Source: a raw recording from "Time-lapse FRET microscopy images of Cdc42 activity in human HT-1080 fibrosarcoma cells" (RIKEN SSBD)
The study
Cells transfected with Raichu-Cdc42 (11 recordings) or Raichu-Rac1 (8 recordings) were replated on collagen-coated glass for about 1 hour, then imaged during spontaneous random migration, to relate local GTPase activity to edge protrusion and retraction.

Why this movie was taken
It is one of the 8 Rac1 recordings, not chosen for any event. The live cell is in 10% serum; no drug or stimulus is recorded. Widefield, 60x oil. Left, grey: CFP + FRET (YFP) emission, the amount of membrane-targeted sensor, not activity. Right, same field and time: FRET/CFP ratio, reporting Rac1 activity, from blue (1.67) through green and yellow to red (2.05); brightness follows sensor intensity and very dim areas are black. Each panel is 135 µm wide, 0.329 µm per pixel. 121 consecutive frames; the interval is uncertain (archive 10 min, about 1 min inferred as more likely), so use frame numbers. Background was subtracted and channels smoothed before division. There is no bleaching correction, so slow whole-cell colour drift may be technical; fine speckle is noise, and ratios at dim edges or debris are unreliable.

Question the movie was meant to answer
How does local Rac1 activity relate, in space and time, to movements of the cell edge?

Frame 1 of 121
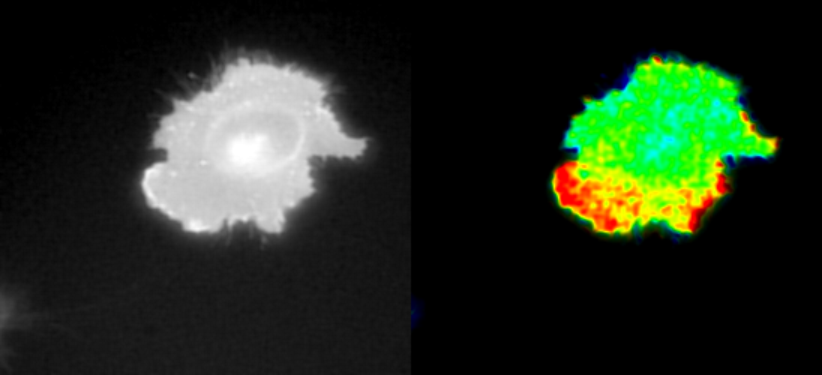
This HT-1080 fibrosarcoma cell, recently replated on collagen, already has a polarised Rac1 system, although one frame cannot show whether its edges are moving. Rac1 is a membrane switch: GEFs load it with GTP and GAPs turn it off. In other migrating cells, Rac1-GTP activates the WAVE complex and Arp2/3, and the resulting branched actin pushes out lamellipodia, while adhesions and myosin anchor and retract the rest. In the Raichu sensor, active Rac1 binds a PAK domain in the same molecule, which raises FRET, so the ratio reports the local GEF/GAP balance.

The cell is well spread, with the nucleus as an oval outline and a bright sensor pool beside it, probably Golgi and other internal membranes plus greater cell thickness. Rac1 activity is highest in two broad lobes on one side, peaking near their margins and declining inward over many micrometres to a low around the nucleus. The larger lobe has a smooth, sensor-rich rim, probably ruffled or folded membrane. The opposite margin has lower activity and fine spikes, either filopodia or retraction fibres; a tapered lateral process has a small active tip. The lobes are the likely protruding front. The movie will test whether Rac1 activity rises before, during or after edge advance, and falls with retraction.

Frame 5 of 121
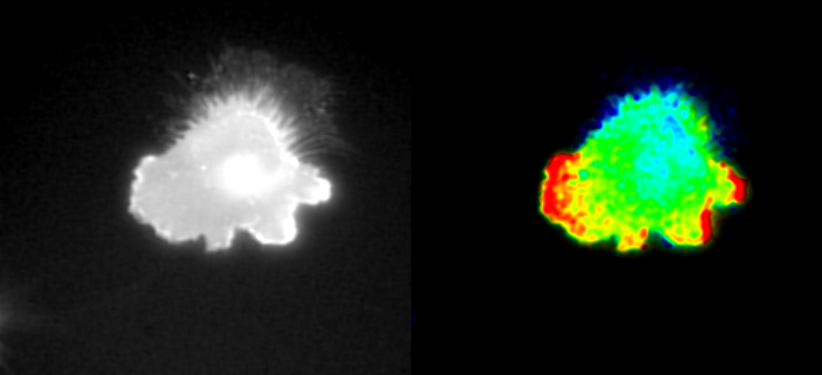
The cell is now migrating: its rear detaches and draws in while the Rac1-rich side creeps forward, so the active lobes are indeed the front. The opposite margin retracts roughly 13 µm, mostly after frame 3, leaving a fan of thin membrane strands still attached to the collagen. The fine spikes there now read mainly as retraction fibres. Actomyosin contraction pulling against adhesions probably drives this; the cell body brightens and hides the nuclear outline, consistent with thickening as the spread area shrinks.

Rac1 activity falls modestly across the retracting rear and around the nucleus, while the left lobe stays highly active and advances about 4 µm. On the right flank, a margin already active in frame 1 grows into a rounded, strongly active lobe, so high activity precedes and accompanies this protrusion. The tapered process beside it loses its active tip by frame 2, before most of its withdrawal, though that tip is small and dim. Correlation alone cannot show that Rac1 drives either movement.

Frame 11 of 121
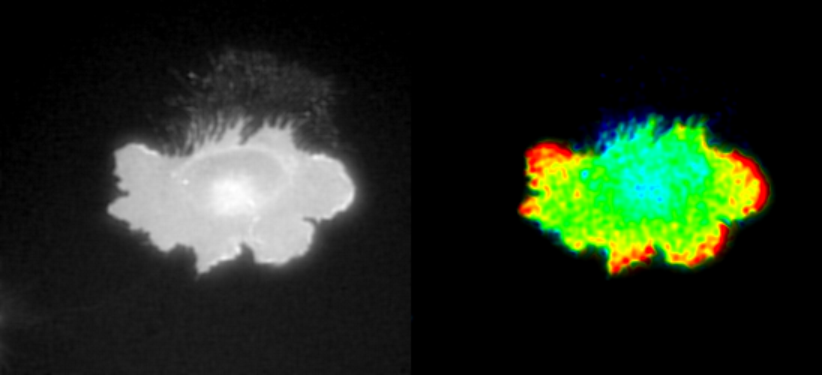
The cell is shifting from detaching its rear to spreading on several fronts. The rear withdraws quickly until about frame 7, then slows, leaving an increasingly beaded membrane footprint on the collagen. The nucleus reappears as an oval outline, so the cell body is probably flattening again.

The right lobe advances roughly 7–11 µm and fans out while its Rac1-active tip broadens into a crescent that follows the moving edge, with activity declining inward. That fits local GEF activity at the edge, with GAPs switching Rac1 off behind it, though the ratio cannot identify either. The lower lobes also extend, with activity concentrated along their margins. The left lobe still gains 4–8 µm, but its advance stops by about frame 10. Its broad active zone shrinks to an upper patch and a small lower tip by frame 11, while the edge between them becomes notched.

A small active spot appears on the right of the rear in frame 7, and a short projection grows there through frame 10 before its activity fades. Low rear activity is therefore not fixed, although this thin margin is less reliable.

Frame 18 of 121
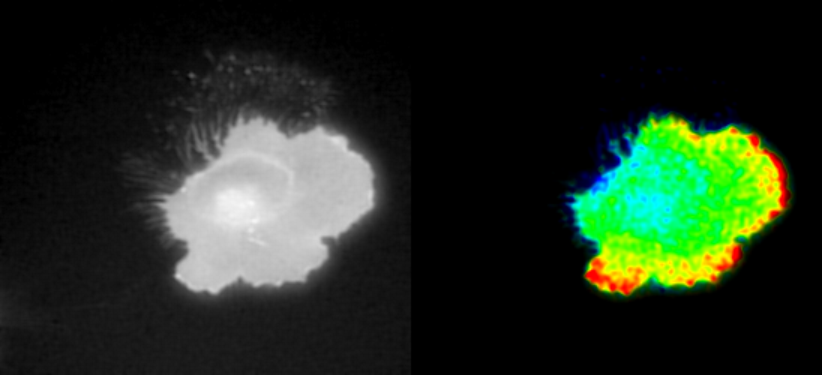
The cell is repolarising: it abandons the left lobe and reinforces its right and lower fronts, so the left lobe called a front earlier was only a transient one. The lobe has already stopped advancing when its Rac1 activity falls. Its lower part fades by frame 13, and that margin withdraws 6–11 µm over frames 13–16. The upper patch shrinks only by frame 15, and its tip stays nearly in place until frame 16. The whole lobe then collapses by roughly 15 µm by frame 18, leaving a fan of retraction fibres. In each part, arrest comes first, then loss of activity, then the main retraction. Probably branched actin assembly and new adhesions fail before myosin tension pulls the margin free. The drop spans well-filled cytoplasm, so it is not just a dim-edge artefact.

The right lobe advances about 7–8 µm and broadens behind its active crescent. The two lower lobes merge, with activity strongest at the advancing lower-left corner. A small active patch on the rear's right shoulder in frames 15–17 accompanies a blunt local protrusion, then weakens. The nuclear outline tilts and shifts as the left side collapses, presumably carried by contraction.

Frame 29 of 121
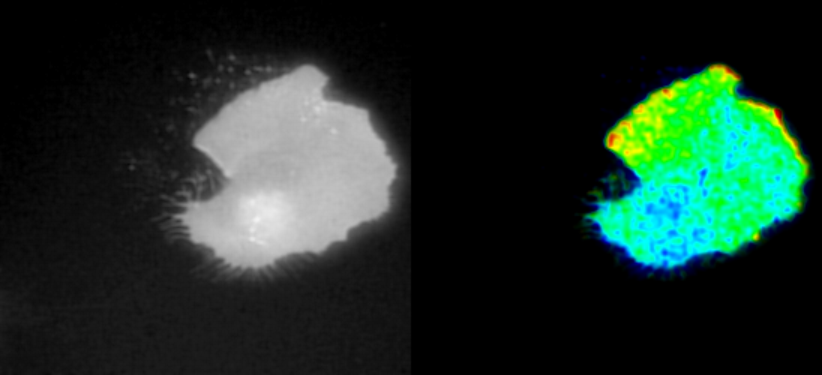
The cell is reversing its axis: the former rear becomes its main front, while the merged lower front loses Rac1 activity and becomes a rear. Activity in the lower lobe fades strongly by frame 23, as its advance ends, while its lower-left corner stays nearly in place through frame 25. It then withdraws roughly 12 µm by frame 29, leaving retraction fibres, so this second lobe also loses activity before collapsing.

The upper margin extends up to 20 µm, partly over the old footprint. In frame 25 a small active tongue pushes out among the old fibres; by frame 29 it belongs to a broad, active lobe. At this sampling its activity rises with protrusion, not clearly before it. Because upper activity rises as the lower falls, bleaching alone cannot explain the pattern; the fronts probably compete for GEFs, actin or membrane.

The right edge advances about 7 µm, slowing as its active crescent thins and shortens. Several bright puncta near the new notch lie exactly where beads of the old footprint were, so they are probably membrane remnants that the cell has grown over, not new vesicles.

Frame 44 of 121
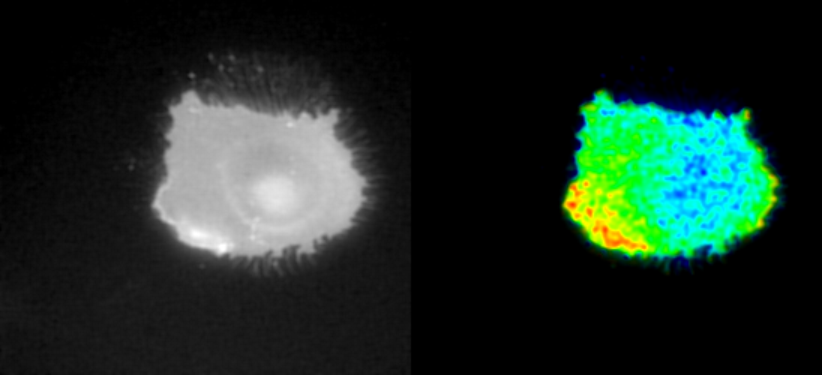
The cell is steering by moving its front along its perimeter: the Rac1-active zone passes from the upper lobe down the left margin to the lower-left corner. From frame 34 the left part of the upper lobe bulges outward. By frame 41 this highly active lobe has overgrown the notch and the retraction fibres left by the earlier collapse. Such sideways spread probably reflects local positive feedback among Rac1, its GEFs and actin, with older sectors switching off behind it; membrane flow could contribute. The sensor-rich lower-left rim in frame 44 is probably ruffled or folded membrane.

Loss of activity again leads the main retraction. The right crescent fades by frame 31 as that edge starts to slip back, and the edge then draws in about 10 µm. The upper margin stays active to frame 34, dims by frames 37–39, and collapses 15–20 µm, mostly over frames 39–43, leaving fibres. Retraction is not final, however: the right margin regains a thin active rim by frames 39–41, with only a few micrometres of new advance.

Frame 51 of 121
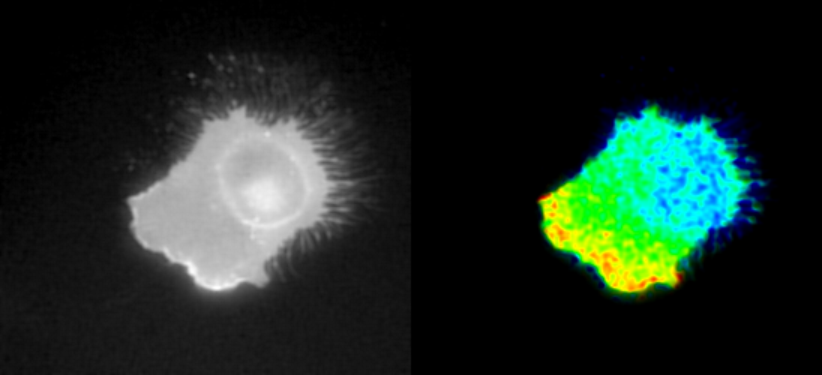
The cell has resolved its competing edges into one front and one rear, the clearest front–rear axis so far. The Rac1-active zone stays on the lower-left side and spreads along its margin. The lower tip extends about 13 µm, with activity rising as it grows (frames 45–47), while the left corner, already highly active, gains roughly 8 µm. Activity grades from this front to a low around and behind the nucleus, fitting Rac1 activation near the edge and inactivation or dilution farther back.

The other edges lose the contest. The upper-left flank dims by frame 46 and withdraws mainly over frames 46–50. The right margin's renewed active rim fades by about frame 46 as that edge starts a retraction of some 13 µm, drawing out long fibres, so its recovery was brief. There, loss and retraction nearly coincide.

The nucleus hardly moves, so the rear closes in on it while the front spreads away. Probably actomyosin clears the rear before the cell body is hauled forward.

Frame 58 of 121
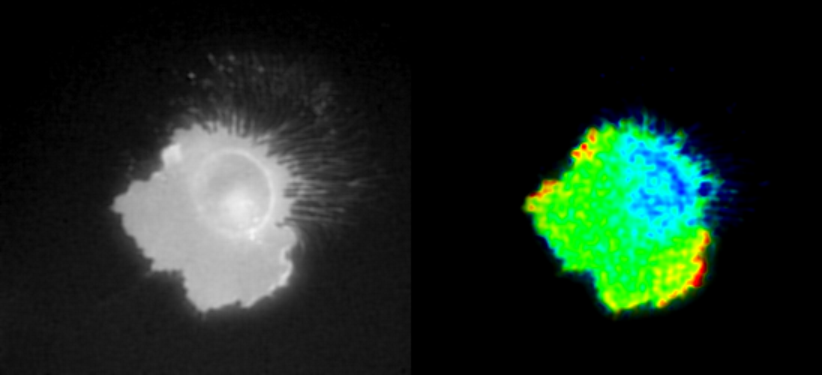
The cell finally hauls its body forward, while its single front splits, so the clear axis of frame 51 was brief. The rear withdraws about 12 µm, leaving long fibres, and the nucleus shifts roughly 10 µm toward the left front. This supports a spread-first, body-later sequence, probably actomyosin-driven.

Rac1 activity declines across the middle of the old front over frames 51–55, and that margin turns jagged and nearly stalls from frame 53 without collapsing. Here loss and arrest coincide, and lost activity need not bring prompt retraction. A small active spot at the lower right corner in frame 51 instead grows into a crescent by frames 55–58, as this flank advances 8–10 µm beside retracting fibres. The sensor-rich rim, probably ruffled membrane, follows it. Here activity precedes and then accompanies protrusion.

The upper-left flank also reactivates: activity rises from frames 52–53 as it bulges outward, ending in an active, sensor-rich nub at frame 58. Flanks bordering the rear evidently remain excitable, while the rear itself stays low.

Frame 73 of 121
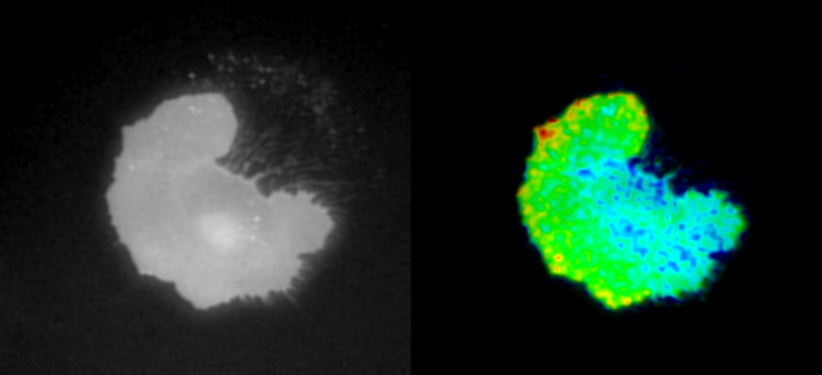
The cell settles a contest between the two flanks bordering its low-Rac1 rear: the upper-left one joins the left front while the lower-right one is switched off. Both first protrude around the slowly retracting rear, bending the cell into a crescent. The reactivated upper nub extends roughly 10–15 µm by frame 68, with Rac1 activity strongest along its moving tip and outer corner, then broadens sideways over old retraction fibres.

The right lobe advances about 12 µm behind a strong active crescent through frame 65. Its activity weakens by frame 68 and is largely gone by frame 71, as the tip stalls. Only the flank below it has withdrawn a few micrometres, leaving short spikes, so activity loss first accompanies arrest rather than collapse. Probably actin assembly stops while adhesions still hold.

The stalled lower-left margin recovers only after the neighbouring lower tip has drawn back slightly (frames 58–62). It begins to spread again around frames 63–65 and fills its notch mostly over frames 66–72, while a thin active rim forms along it from about frame 67. Here activity rises with edge recovery, not clearly before it.

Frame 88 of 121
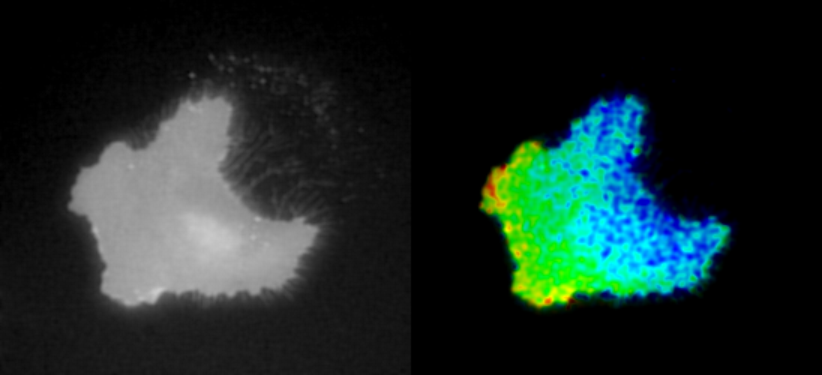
The cell drops its upper arm and confines Rac1 activity to the left and lower-left front, so the upper flank's merger with that front was brief. Activity fades first along the arm's outer side and base (frames 75–78). That margin then draws in mostly over frames 80–83, leaving short spikes. A last active rim, facing the rear, accompanies a few micrometres of spreading before disappearing by frames 85–88. The tip stops advancing by about frame 82 and has drawn back only 3–4 µm by frame 88, so lost activity again accompanies arrest and slow slippage, probably because adhesions still hold.

The left margin already carries an active band at frames 75–78, before its fastest advance (frames 78–81), and gains about 12 µm. The lower-left corner extends similarly and ends with a sensor-rich, probably ruffled rim. The edge between them is active but lags, so Rac1 activity alone does not set speed.

The former lower tip dims and withdraws about 5 µm. The right arm relights only briefly near frame 81, then tapers. The perinuclear pool shifts only about 4 µm, so the body again trails the front.

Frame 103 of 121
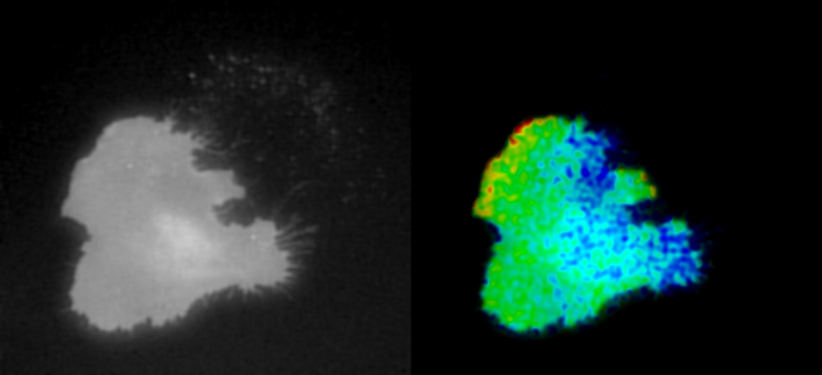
The cell pulls down its idle upper arm and then rebuilds its front beside it. The arm, which had lost activity by frames 85–88, now shortens roughly 10 µm, mostly by frame 93. Its stall was therefore a delay before retraction, probably until adhesions yielded.

At the lower-left corner, Rac1 activity peaks around frames 91–95 as the edge gains 8–10 µm, then fades by frame 103 as advance stops after frames 98–99. The left margin above it dims over frames 92–98 and slips back about 2 µm, then advances again as a strong active band returns by frames 101–103. The notch beside the arm begins to fill by frames 93–94 while local activity is still low, but most of it fills over frames 97–100, as activity rises there. Here activity lags the first spreading and accompanies the rest.

Small active nubs appear in the concave rear at frame 98 and become a tongue about 10 µm long by frame 103, active at its tip, so the rear can also switch Rac1 on. The lower edge of the right arm gains 3–4 µm with a thin active rim over frames 91–97; the rim disappears by frame 101 as the arm retracts again. The perinuclear pool moves 7–10 µm leftward, so the body is catching up.

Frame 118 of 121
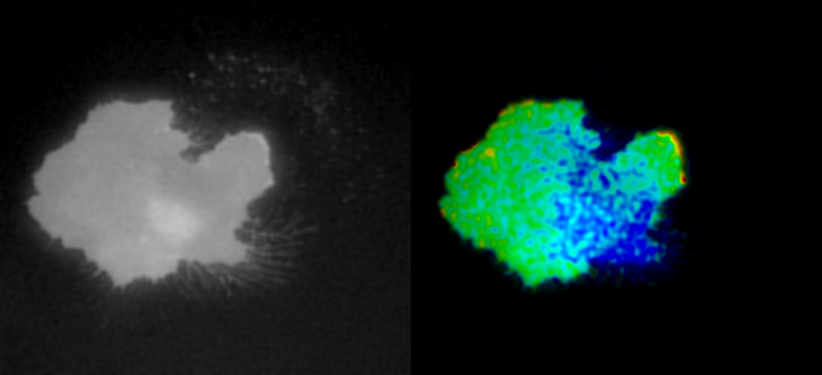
The cell swaps its lower front for two opposed ones, the left front and the tongue from the former rear. Rac1 activity in the lower-left lobe falls between frames 103 and 105, while its margin barely moves; that margin then withdraws roughly 15 µm by frame 111, leaving a curtain of retraction fibres. Loss again leads collapse.

The left lobe carries its strongest activity through about frame 113, advances about 11 µm until frame 115, then nearly stalls as its band thins. It also spreads downward, and by frame 118 an active lower corner is growing over those fresh fibres, so the collapsed zone is soon usable again.

The tongue becomes a broad lobe, gaining 10–15 µm behind a persistent active crescent and a sensor-rich, probably ruffled rim. Beside it, the long-inactive right arm retracts about 14 µm, mostly after frame 111. Rac1 stays low between the two fronts, suggesting locally sustained activation rather than a cell-wide rise. The perinuclear pool shifts about 6 µm away from the collapsed lower edge, probably through contraction.

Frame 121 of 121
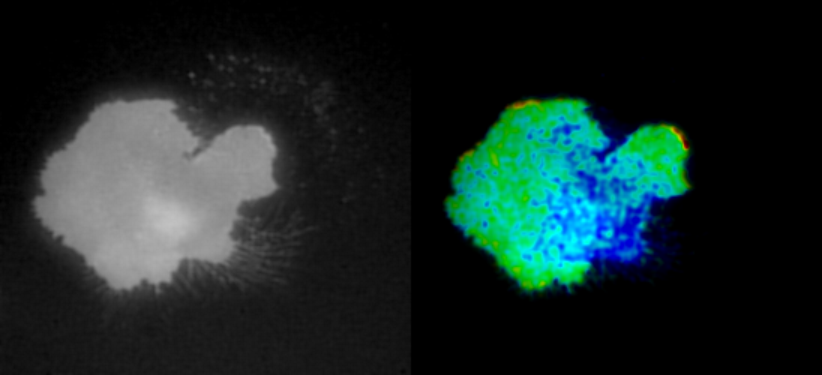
The cell ends the recording with no stable polarity: its left front is weakening while the tongue and lower corner still grow slowly. Rac1 activity declines modestly across the left lobe, and its leftmost margin draws back about 2 µm, turning the stall of frame 118 into a slight retreat; only short active stretches remain along its upper edge. The tongue gains about 2 µm, mostly at its upper side. Its active crescent breaks up and shifts between frames, probably because actin assembly at the edge is patchy. The lower corner, still active, spreads about 2 µm over the fresh fibres. The low-Rac1 remnant of the right arm withdraws about 5 µm, leaving its fibres attached.

Across the movie, high Rac1 activity usually marks spreading edges. It tends to fall once an edge has stopped advancing but before that edge retracts fast, which is why its loss often leads major retraction by several frames. The stalled active margins, inactive margins that held, and activity that rises with or after spreading show that adhesion, contraction and other actin regulators probably also set edge motion.

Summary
This HT-1080 cell migrates by repeatedly choosing and abandoning fronts. Rac1 is locally loaded with GTP and inactivated. Known downstream steps are WAVE and Arp2/3, which build lamellipodia, while adhesion and myosin (not imaged) probably hold and retract the other edges.

Early on, the old rear detaches (frames 1–5), and right and lower fronts replace the collapsing left lobe (11–18). The former rear then becomes an active front as the lower one fades (18–29). Activity moves around the left perimeter to the lower left (29–44), giving the clearest front–rear axis at frame 51, with low Rac1 around the nucleus. The body follows by frame 58. Flanks then reactivate and compete (58–73), an upper arm loses activity and later shortens (75–103), and a tongue grows from the concave rear (98–118). The cell ends with several fronts and a net perinuclear shift of roughly 35 µm. The overall ratio falls, but without bleaching correction this may be technical.

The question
The movie answers partly. In space the link is clear: high Rac1 activity usually borders spreading edges and declines inward, while retracting edges are low (frames 18, 51, 118).

In time, activity mostly follows movement closely. Around the whole perimeter, activity relative to the rest of the edge correlates with edge velocity at about 0.6 in the same frame and 0.7 one to two frames after the movement, but less than 0.4 three frames before it. Two other Rac1 cells peak about one frame or less after movement. Other studies also report Rac1 peaks after peak edge velocity [PMC10297213], although one finds high Rac1-GTP 20–30 s before protrusion starts [PMC8942371], which this sampling might miss. Single events vary: activity precedes and accompanies some protrusions (right flank, 1–5; lower right, 51–58), rises with others (upper margin, 25–29), and lags the first spreading elsewhere (beside the upper arm, 93–99).

Before fast retractions, advance typically stops first, then activity falls, then the edge collapses. Loss therefore often leads major retraction by several frames (13–18, 23–29, 103–111), but it can coincide with it (right margin, 43–51) or accompany only arrest (68–73). Rac1 activity is thus a good marker of edge movement, a weak advance predictor, and not shown to be causal. The uncertain interval prevents lags in minutes, and all cells are unperturbed.

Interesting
1. Edges that lose Rac1 activity retract after very different delays: the left lobe within several frames (13–18), the upper arm only after a stall (85–93). Adhesion lifetime may set the delay. The variation is clear; the mechanism is a guess. Co-image paxillin and myosin light chain, then switch Rac1 off locally with light, with and without ROCK inhibition.

2. New active lobes regrow over retraction fibres left by earlier collapses (25–29, 34–41, 111–118). The fibres or residual adhesions may guide or ease re-protrusion, but the cell may simply revisit nearby ground. Regrowth is clear, preference uncertain. Compare protrusion frequency over fibres and over clean collagen, and after severing fibres by laser.

3. The first retraction leaves beaded, sensor-containing membrane. Many beads keep their positions to frame 121, even though the cell grows over part of this footprint (26–40) and then withdraws again. They could be migrasomes, which form on retraction fibres with tetraspanins and integrins [PMC9950420, PMC5674152], or simple fibre fragments. Persistence is fairly certain, identity is not. Test for TSPAN4 and integrins, use electron microscopy, and follow whether neighbouring cells take the beads up.

